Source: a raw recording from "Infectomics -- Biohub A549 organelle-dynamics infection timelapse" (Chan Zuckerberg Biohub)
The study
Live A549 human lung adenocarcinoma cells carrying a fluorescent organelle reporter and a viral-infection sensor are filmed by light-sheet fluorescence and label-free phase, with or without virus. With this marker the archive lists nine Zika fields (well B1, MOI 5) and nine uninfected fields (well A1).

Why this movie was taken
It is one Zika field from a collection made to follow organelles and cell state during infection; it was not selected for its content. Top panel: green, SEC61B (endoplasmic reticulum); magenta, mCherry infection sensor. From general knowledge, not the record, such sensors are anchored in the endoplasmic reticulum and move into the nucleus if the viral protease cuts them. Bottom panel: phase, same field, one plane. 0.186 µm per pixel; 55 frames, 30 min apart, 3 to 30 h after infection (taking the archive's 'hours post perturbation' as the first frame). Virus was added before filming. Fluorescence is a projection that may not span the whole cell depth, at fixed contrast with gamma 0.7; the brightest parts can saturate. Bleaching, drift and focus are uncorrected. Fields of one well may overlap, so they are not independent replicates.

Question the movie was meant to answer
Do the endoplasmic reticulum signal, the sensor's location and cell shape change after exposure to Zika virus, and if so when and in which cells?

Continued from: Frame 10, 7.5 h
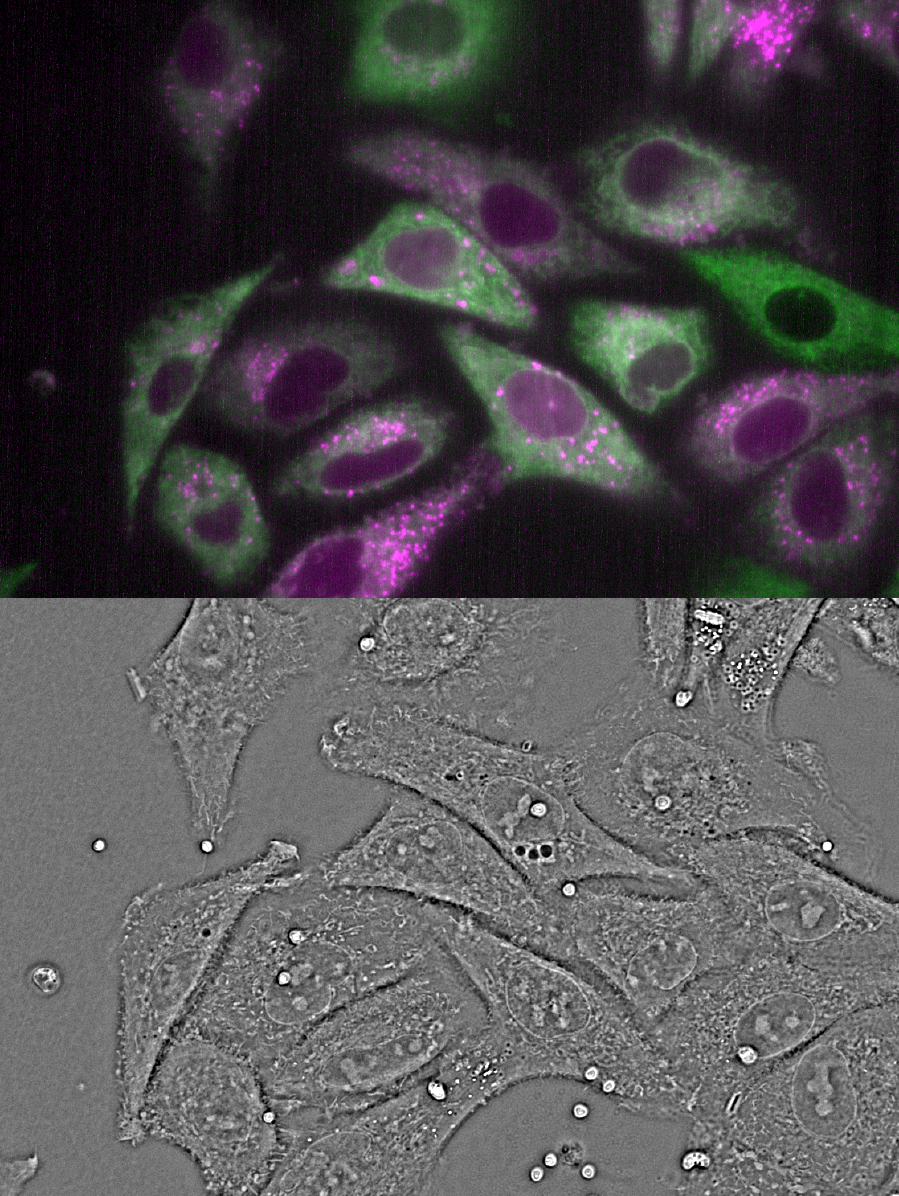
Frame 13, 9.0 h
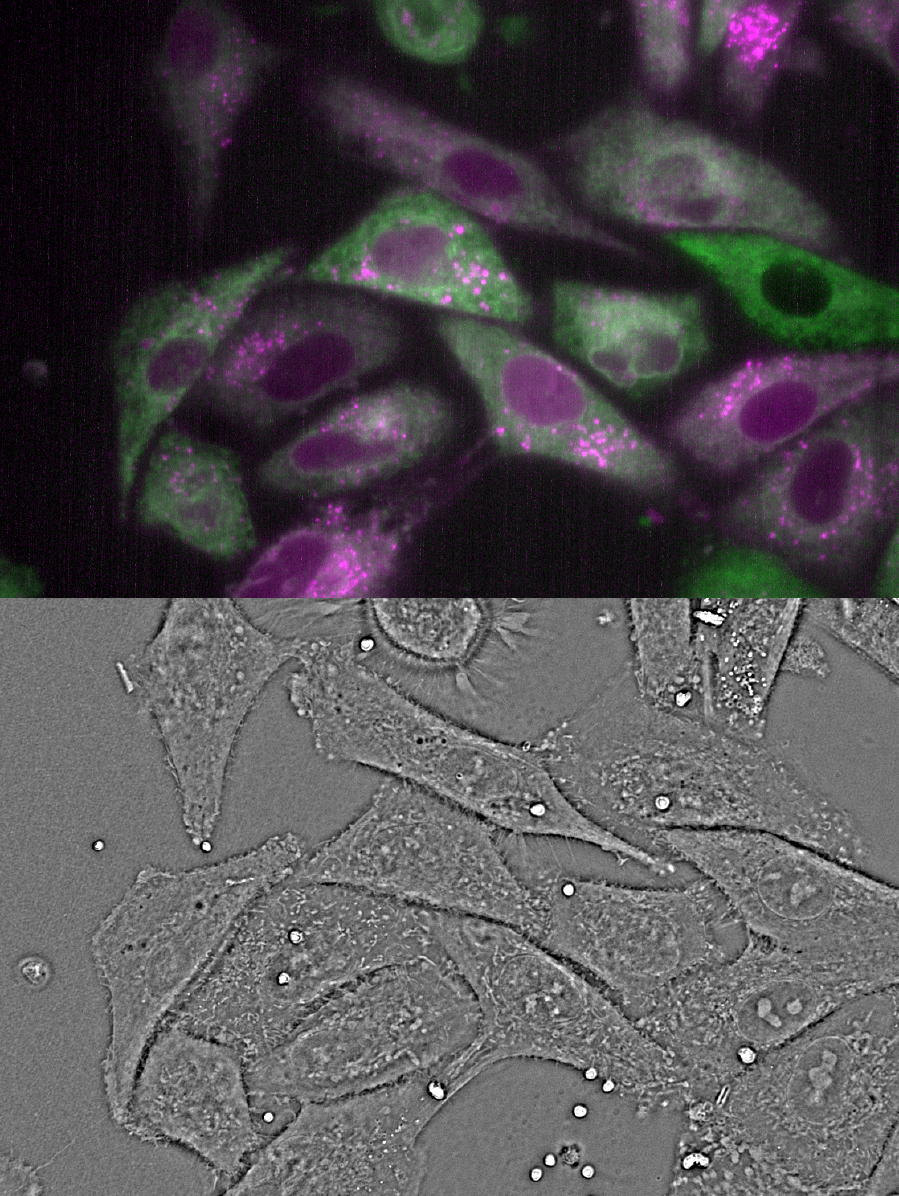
One SEC61B-rich cell at the top edge is pulling in its margins. It was broad and flat at 7.5-8 h, narrows by 8.5 h, and is a compact round body with radiating retraction fibres at 9 h. Cortical contraction with loss of adhesion would do this. Mitotic rounding is a good candidate, since its nuclear outline blurs too, but no chromosomes are visible and the field edge cuts the cell. Stress or virus-induced rounding remains possible.

The cell below the spindle cell has withdrawn most of its long process, leaving a thin strand as its sensor puncta move back toward the body. The vacuolated cell has lost its three small vacuoles by 8.5 h while narrowing into a spindle, which further weakens progressive vacuolation.

The compact cell's nucleus looks smoother at 8-8.5 h, then splits again into SEC61B-rimmed lobes, so it is still deforming or turning.

The first hint of sensor release may be here. In the triangular and left cells nuclear mCherry climbs by about a quarter to a half and roughly matches the cytoplasm by 9 h. Measured uninfected nuclei at a similar time hold about 0.4-0.7 of their cytoplasmic level, so early protease activity is possible, though the rise is small.

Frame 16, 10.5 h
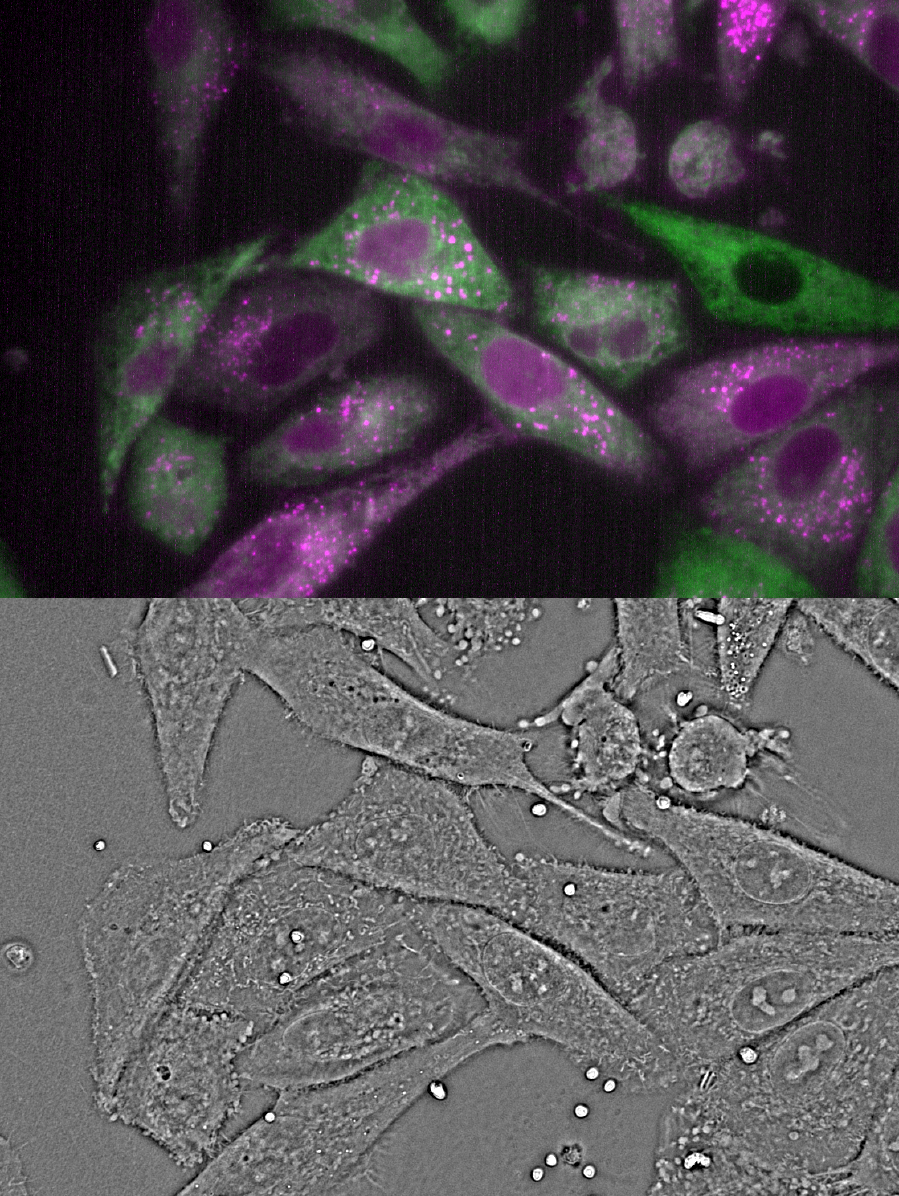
The upper-right cell has most likely divided, so Zika exposure has not stopped every cell from cycling here. It is still flat at 9.5 h. By 10 h it has contracted into a thick body with a tail, its SEC61B network coarsened around an irregular clearing without a clear nuclear rim, as expected if chromosomes exclude ER after envelope breakdown. At 10.5 h two similar-sized, blebbing round bodies sit side by side. Apoptotic fragmentation could also bleb, so respreading would be the decisive test.

The top-edge cell's rounding now also looks mitotic: it gives way to finger-like processes by 9.5 h, then to two SEC61B-rich bodies, one elongated and spreading, though the field edge hides part of this.

The sensor is now shifting toward nuclei in cells that have not divided. Nuclear mCherry in the triangular cell is about double its 3 h level and exceeds its cytoplasm; the left and oval cells have also passed that point. Uninfected nuclei stay dimmer than their cytoplasm, so gradual cleavage by viral protease is the likeliest reading. Cytoplasmic puncta persist beside the shift. The cell below the spindle cell rebuilds its process as a broad, ER-filled extension by 10.5 h, so its withdrawal was reversible.

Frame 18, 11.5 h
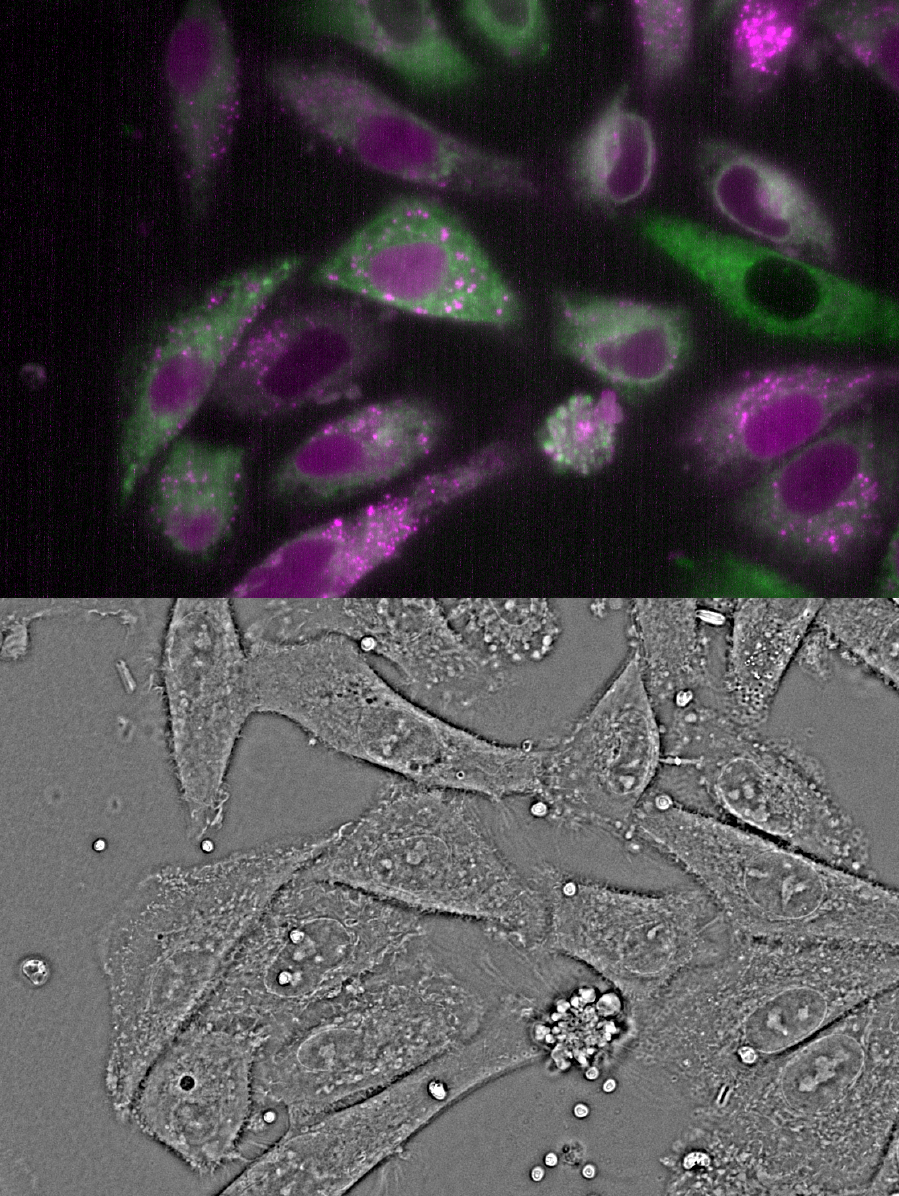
The spindle cell has collapsed, most likely by apoptosis. It is still flat, with an intact nucleus, at 11 h; by 11.5 h it has pulled off its neighbours into a small cluster of blebs, with SEC61B broken into coarse lumps and the sensor in a central spot and a protruding lobe. Caspase-driven actomyosin contraction would act this fast. Mitotic rounding can also bleb, but this shrunken, grape-like body lacks the clearing seen in the dividing cell; failure to respread would settle it. Just before collapse its nucleus was about a third brighter in mCherry than its cytoplasm, a state not seen in the measured uninfected cells. That makes Zika a plausible trigger, but nuclear mCherry did not rise sharply first and the triangular cell is similarly shifted without dying, so the cause is not shown.

The upper-right pair has passed the test set earlier: both cells respread by 11 h with single, SEC61B-rimmed nuclei, so division is confirmed and nuclear envelopes have re-formed. The two top-edge cells now show nuclei too, supporting division there. Across undivided cells the nuclear share of mCherry keeps rising, which focus alone would not produce so steadily; continuing protease release fits.

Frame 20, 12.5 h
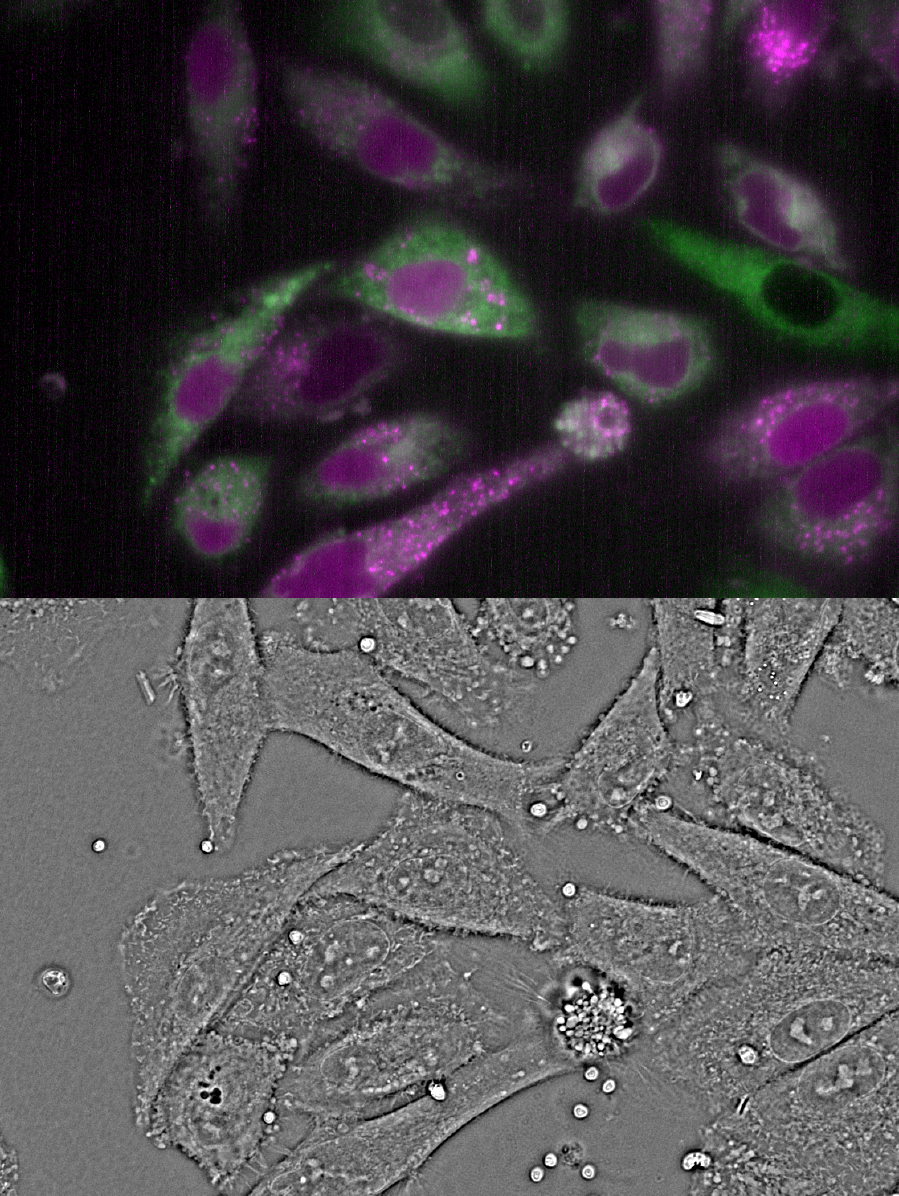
The collapsed spindle cell is following a death course: an hour on it has neither respread nor split, whereas the upper-right cell passed from rounding to respread daughters within about an hour. It is still a compact, blebbing body with retraction fibres, and its sensor signal shifts from a protruding lobe to a small ring while SEC61B weakens relative to it. Continued apoptotic packaging of its contents would fit, but the trigger remains unknown.

The cell below it extends its process toward the dying body, and sensor puncta that lay near its nucleus spread along the process. Outward vesicle transport into space the dying cell vacated is likely; no engulfment is visible.

The lower-left cell's single vacuole becomes a cluster by 12.5 h, matching a gap in its ER. Fragmenting or newly formed endosomes could do this. Zika can cause ER-derived vacuolation in other cells (PMC6971992), but no clear SEC61B rim supports that here, and the earlier vacuolated cell recovered. At the same time this cell's nucleus, hard to make out at 11 h, becomes distinctly mCherry-bright. The triangular, left and oval nuclei now hold about 1.6-2 times their cytoplasmic level, so protease release is probably under way in several cells.

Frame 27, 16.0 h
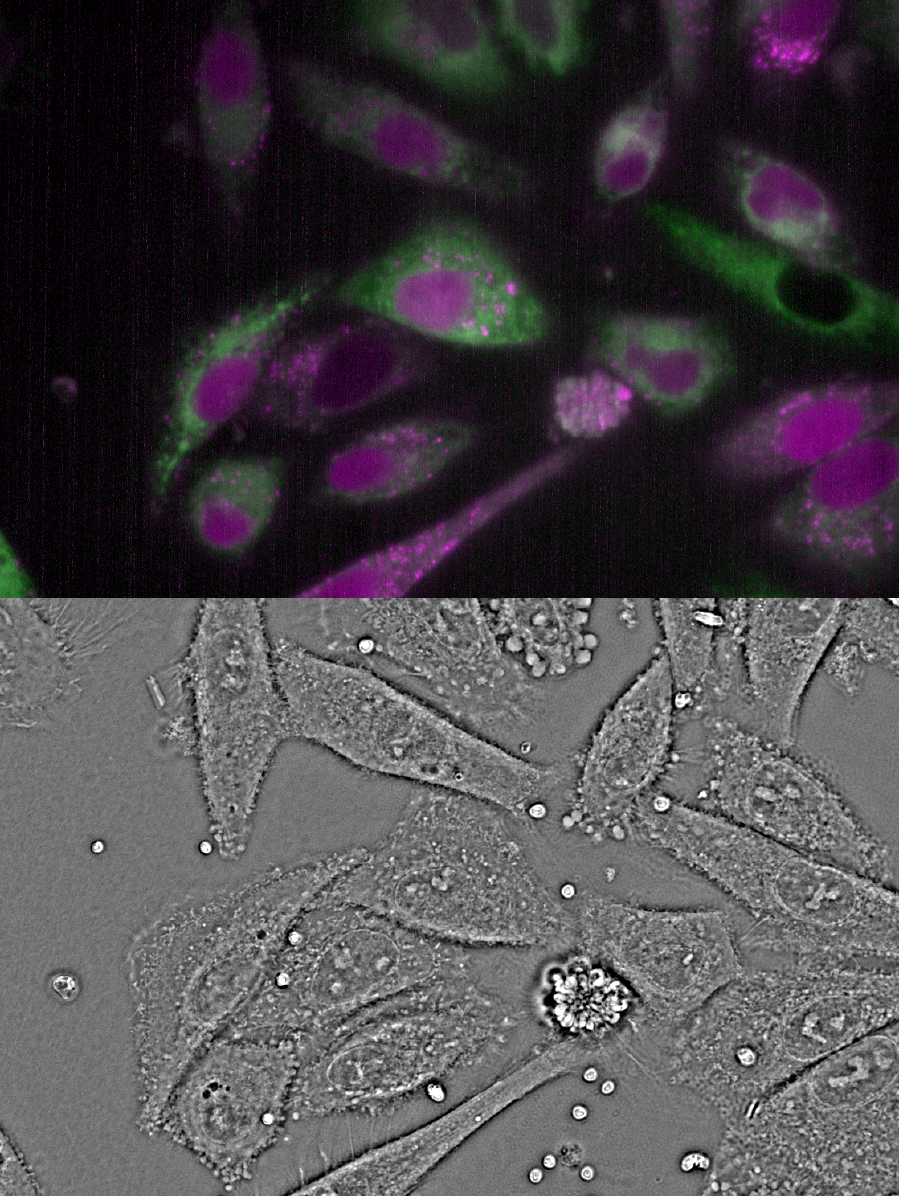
The collapsed spindle cell is almost certainly dead: 4.5 h after collapsing it has neither respread nor divided. Its sensor ring is gone by 14 h, and SEC61B and mCherry become more intermixed as the blebbed body remains compact, consistent with loss of internal organisation. No neighbour visibly engulfs it.

The lower-left cell's vacuole cluster shrinks to little more than one by 14.5 h, but several small vacuoles are back at 15-16 h. They are turning over, not cleared. The cell reaching toward the dead body narrows its process from about 14 h, with fewer puncta along it, probably as adhesions release and it contracts.

Sensor release now looks widespread but uneven. Triangular, left and oval nuclei hold about twice their cytoplasmic mCherry and the compact cell's is past parity, whereas the SEC61B-poor cell beside the oval cell stays near 0.7, like uninfected cells. The SEC61B-richest cell's dark nucleus says little, because it expresses almost no sensor. The upper-right daughters keep a dense SEC61B patch on one side of the nucleus. In A549 cells Zika replication vesicles cluster on one side of the nucleus (PMC13288479), but reassembly after mitosis could also place ER there.

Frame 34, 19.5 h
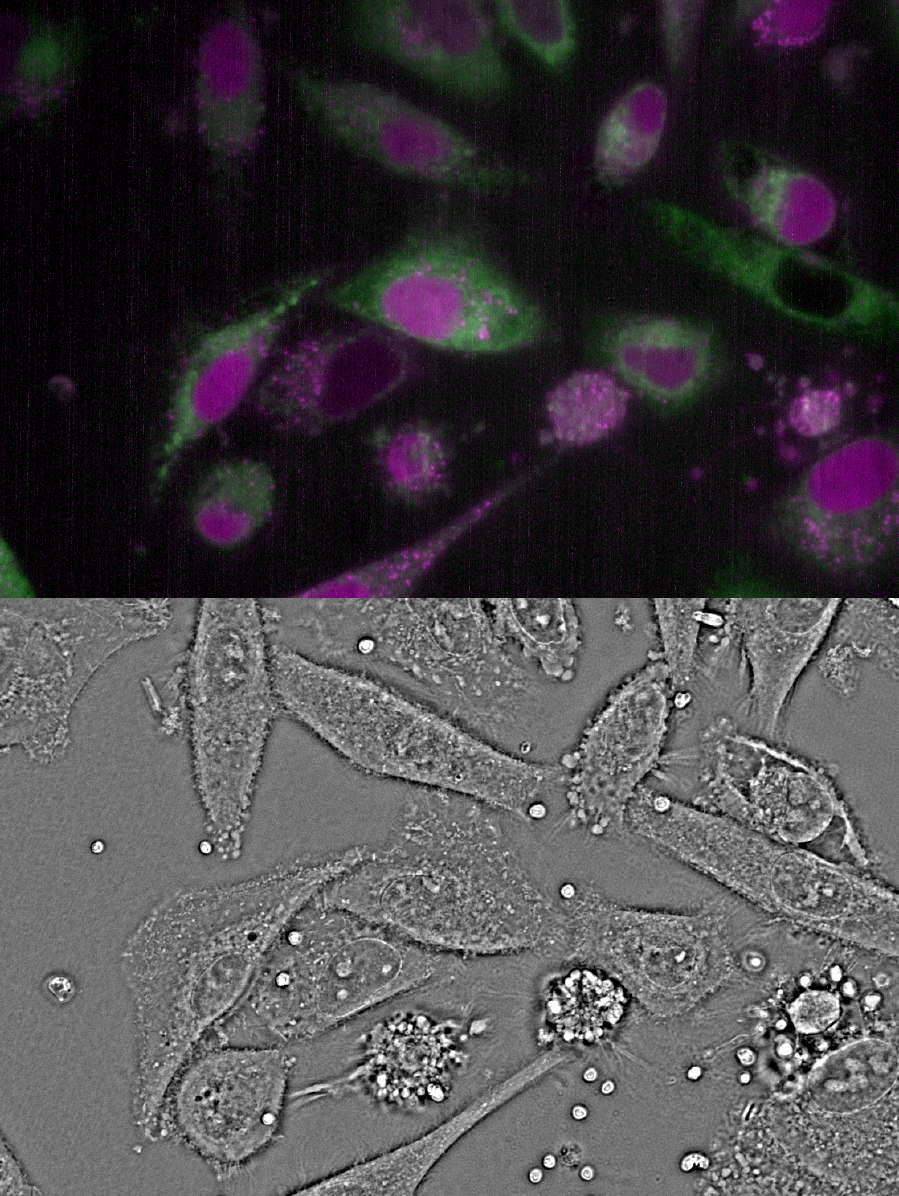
Death is now spreading beyond the first cell. The upper member of the right-hand pair and the oval cell beside the lower-left cell are flat at 17.5 h, yet blebbed and contracted by 18 h. The oval cell leaves retraction fibres; its partner in death forms a large bleb, then by 19.5 h a compact core ringed by mCherry-bearing bodies. Apoptosis is likeliest for both. Both nuclei held more mCherry than their cytoplasm beforehand, which fits protease release, though the similarly shifted triangular and left cells survive.

The cell above the SEC61B-richest one, a daughter from the 10-11 h division, is the best infection candidate. Its ER already lay on one side of the nucleus at 16 h; cavities open in phase at 17-17.5 h, and by 18-19.5 h the ER is packed against a rounder, displaced, mCherry-rich nucleus behind a sharp retracting edge. Its sister, the narrow cell nearby, holds a dense ER mass between two nuclear lobes at 16-18 h; by 19.5 h the nucleus fills the far end and the ER the other. In other cells Zika gathers ER into perinuclear replication compartments from about 16 h (PMC10754076). That fits both sisters, but without viral staining a stress-induced ER cluster remains possible.

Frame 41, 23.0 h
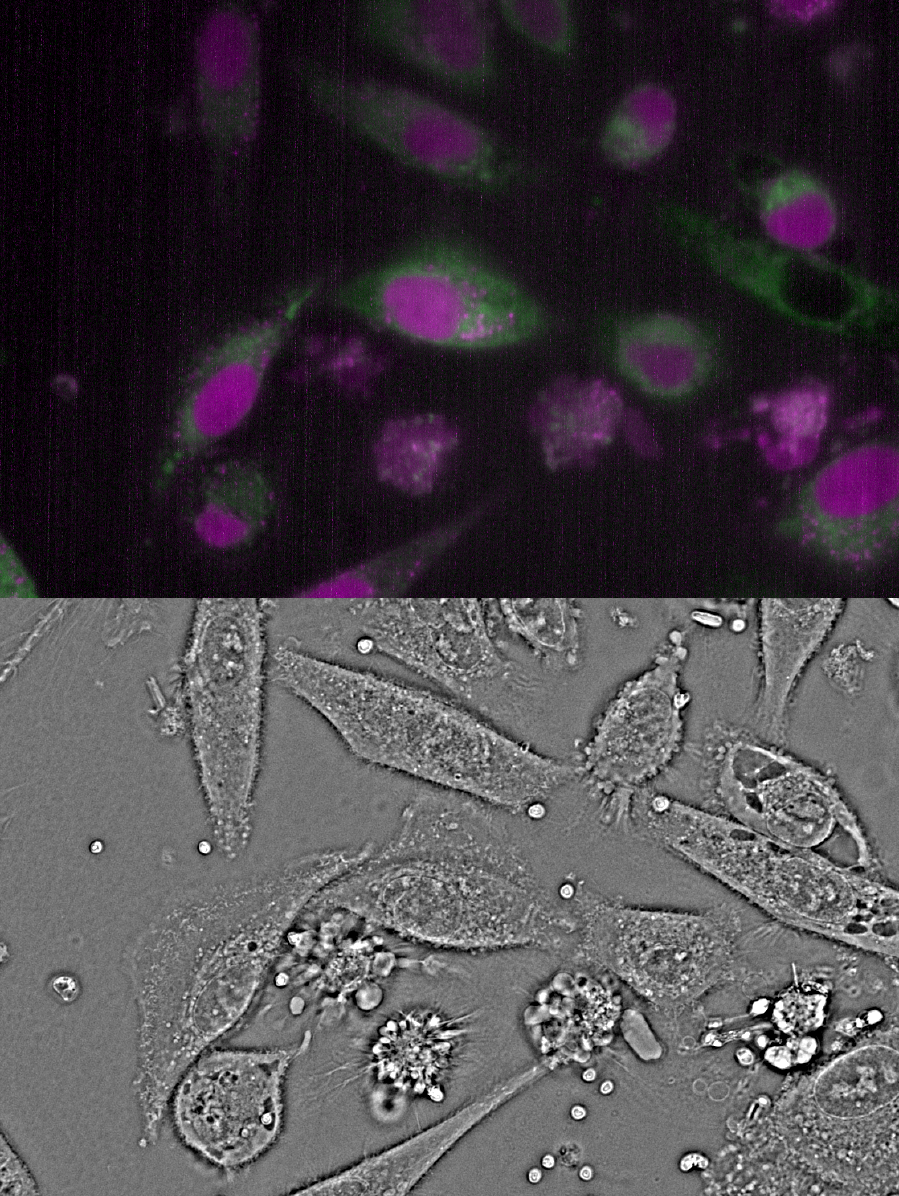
Death claims another cell, this time without the nuclear sensor rise that protease release should give. The SEC61B-poor cell next to the dead oval cell is flat until 22 h; it contracts onto retraction fibres by 22.5 h and is blebbed by 23 h. Apoptosis is likely. It does carry sensor, yet its nucleus held only about 0.7-0.9 of its cytoplasmic mCherry throughout, as in uninfected cells, while survivors such as the triangular cell exceed twofold. Infection without detectable cleavage, bystander death and stress all remain possible.

The oval cell keeps a compact, nucleus-like mCherry mass until 22 h, then spreads it through the corpse, as nuclear breakdown would. The former spindle cell's remains loosen into larger blebs, probably late membrane failure.

The infection candidate survives with its ER capping a rounder, mCherry-rich nucleus and large cavities beside it. The lower-left cell joins it: it thickens, its ER turns patchy and cavities open along its edge by 22.5-23 h beside a bright nucleus. The SEC61B-richest cell also forms vacuoles by 22.5-23 h; its nucleus is mCherry-dark, but with almost no sensor it cannot report cleavage. Viral vacuolation is plausible, but these cavities are not established as ER-derived.

